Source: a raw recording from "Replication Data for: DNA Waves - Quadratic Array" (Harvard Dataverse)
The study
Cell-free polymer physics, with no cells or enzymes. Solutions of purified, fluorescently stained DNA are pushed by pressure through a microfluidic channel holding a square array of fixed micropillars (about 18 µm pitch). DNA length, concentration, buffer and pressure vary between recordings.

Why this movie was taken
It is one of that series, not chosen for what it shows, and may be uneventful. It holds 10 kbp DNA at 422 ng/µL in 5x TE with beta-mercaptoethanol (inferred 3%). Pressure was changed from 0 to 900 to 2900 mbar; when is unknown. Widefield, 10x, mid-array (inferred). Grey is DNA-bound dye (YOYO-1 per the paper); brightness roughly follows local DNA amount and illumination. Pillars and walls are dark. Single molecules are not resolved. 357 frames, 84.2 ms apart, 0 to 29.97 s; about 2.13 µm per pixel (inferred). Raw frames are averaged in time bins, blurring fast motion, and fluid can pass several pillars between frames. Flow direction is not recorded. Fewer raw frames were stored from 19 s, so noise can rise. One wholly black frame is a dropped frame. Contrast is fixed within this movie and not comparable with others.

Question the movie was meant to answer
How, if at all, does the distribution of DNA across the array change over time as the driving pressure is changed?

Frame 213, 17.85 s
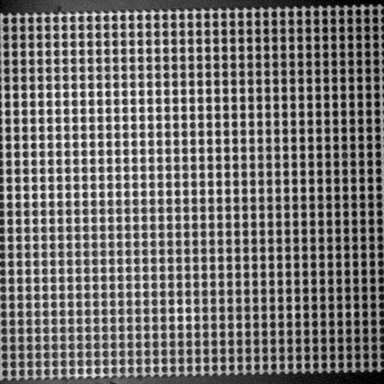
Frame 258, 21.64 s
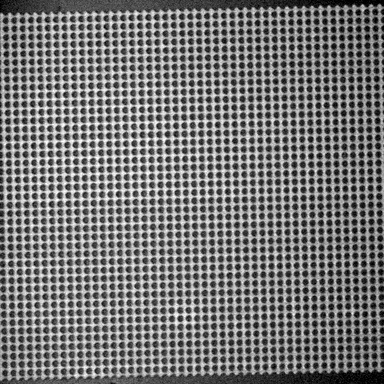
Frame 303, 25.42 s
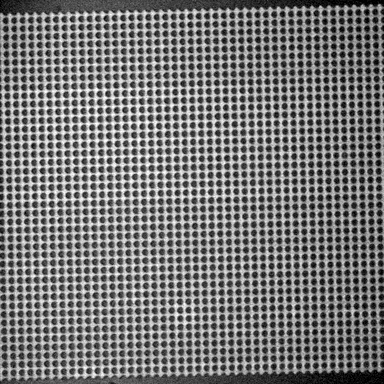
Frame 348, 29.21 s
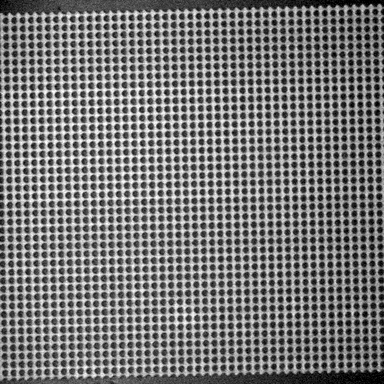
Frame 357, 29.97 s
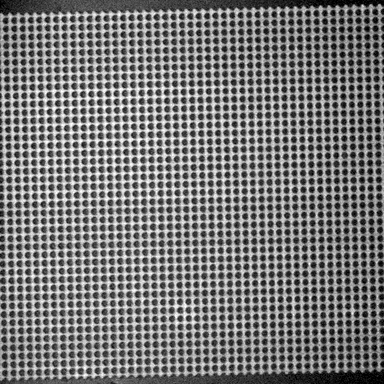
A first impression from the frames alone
10 kbp DNA sorts into rich and poor lanes that persist for about 15 s. Seen: stripes appear from about 14.2 s, shortly after the abrupt change at 13.81 s. They run the length of the view, differ by a few percent and keep mostly the same positions to the end. Established: in related work DNA shorter than the row spacing formed no travelling waves (PMC10893274), and this DNA is about 3.4 µm long against an 18 µm pitch. Inference: short DNA may miss the wave state yet still show a stationary lane-sorting instability, with stretch or stress carried from pillar to pillar. The field is renewed many times a second, so the pattern must be re-made continuously or supplied from upstream. Each lane's level could also be inherited from the inlet.

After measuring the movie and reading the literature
Fast-flowing DNA forms lengthwise stripes, probably fed from upstream
When short DNA is pushed hard through a forest of micropillars, some lanes become a few percent brighter than others for many seconds, but the stripes do not strengthen along the view and their largest jumps tend to arrive from upstream, so the lanes probably inherit a pattern made before the view rather than sorting DNA there.

Lanes of the pillar array do become unequal. At rest they differ from their own reference by about 0.1%; after the rise near 13.8 s they differ by 1.3-2.0% along the full view, with an image shift of 0.04 px. In 2 of 2 movies with a rest period, stripes appear with flow and not before. The 1500 mbar movie, of raw consecutive frames, holds clear fixed stripes too; 200 and 500 mbar are weak evidence.

Three corrections. Weaker stripes with another profile exist at the presumed 900 mbar step. The strong pattern is partly rewritten at about 16.8 s. The largest change is a broad darkening toward both walls, to about 0.8 of rest; DNA loss and optics were not separated there.

The proposed mechanism, lanes sorting DNA from pillar to pillar within the view, is not supported. It predicts stripes that strengthen downstream. In 0 of 9 flowing windows across three movies did they: the downstream/upstream ratio was 0.69 at 900 mbar, 0.88-1.04 at 2900, 1.03-1.05 at 2000 and 1.03 at 1500. One window after switch-off gave 1.21, in decaying flow. A saturated instability formed before the view would pass this test.

If lanes are fed from upstream, jumps should enter on the right, since flow runs right to left. Of 32 lane steps, 23 did; 5 of the 6 individually significant ones did, and 1 did not. Many share one event, delays are near the frame interval, and mostly longer than bright aggregates would suggest. This supports upstream supply without proving it. I put formation upstream at about 70%, with the inlet likeliest, but the inlet was never imaged. Chip defects may contribute: 2900 and 2000 mbar profiles correlate 0.44-0.51 (p 0.03-0.06, uncorrected), while 1500 mbar does not match.

The same group has described stripes in such arrays and attributes them to sample concentration fluctuations and viscoelastic focusing in inlet channels (PMC10893274 caption). The source paper could not be reached. What is left is a 10 kbp case with a time course and a no-growth measurement: a new case of a known kind.

A two-lane alternation at low flow and after switch-off was not found described, but part of it correlates with differences between rest images, so a chip or optical origin is open. Decisive tests: image the inlet and entrance during a step, repeat steps in one and a second chip, and run dye or short oligonucleotides.

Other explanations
1. Local lane-sorting in the viewed array: about 10%. For: stripes strengthen with pressure; one downstream-first jump. Against: 0 of 9 flowing windows grow downstream. A sorting instability already saturated before the view is not excluded; it is counted within the 70% as an upstream source (about 10%).
2. Fixed pillar or gap defects: about 15% as main cause, likely as contributor. For: 2900 and 2000 mbar profiles correlate 0.44-0.51, shift-null p 0.03-0.06, uncorrected for 10 pairs tested. Against: 1500 mbar correlates only 0.11-0.20 with them in the same field; patterns jump within a run. A persistent inlet asymmetry would also repeat partly.
3. Focus, tilt or image shift: under 5% for the stripes: shift 0.04 px and single-lane jumps. May contribute to the broad wall darkening; not separated.
4. Brightness from DNA stretch or dye orientation rather than amount: not separable here; it concerns what the stripes are, not where they come from.

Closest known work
Nearest: PMC10893274 (passages opened), same group, arrays about 8 mm long and 800 um wide, pillar radius about 7 um, gap about 4 um. A caption says 'vertical stripes' in the lower-flow micrographs and in the disordered array are 'most likely a combination of sample concentration fluctuations together with viscoelastic focusing occurring in the inlet channels'. Same: stripes where waves are absent, same explanation. That those stripes run along the flow is my inference. Different: its supplementary movies name lambda-DNA, not 10 kbp; no lane profiles or growth and direction tests in the passages read. Left as new: the 10 kbp case, its time course, and the no-growth measurement.
PMC10603618 (passages opened): waves in triangular-pillar arrays; no stationary lanes in the passages read.
PMC9611613 (passages opened): lateral DNA distributions in sorting arrays; not this effect in the passages read.
PMC5430809 (abstract only): elastic turbulence of entangled DNA in a rheometer, no pillars.
'Lane change in flows through pillared microchannels' (De 2017, reference): title only, a lead.

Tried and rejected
Integer-pixel lane windows: replaced by full-pitch integration because the pitch is 8.39 px. Right-left lag in long windows: near zero at 900 mbar, dominated by aggregate streaks in some windows, and weak once streaks were removed. My first draft rested on one tracked jump (65 ms); counting all jumps gave 23 of 32 upstream-first with one significant counterexample, so that claim is narrowed. Matching steady-movie profiles to this movie: no convincing match. In the 0-2000 movie one segment holding a dark debris disc was left out of a check.

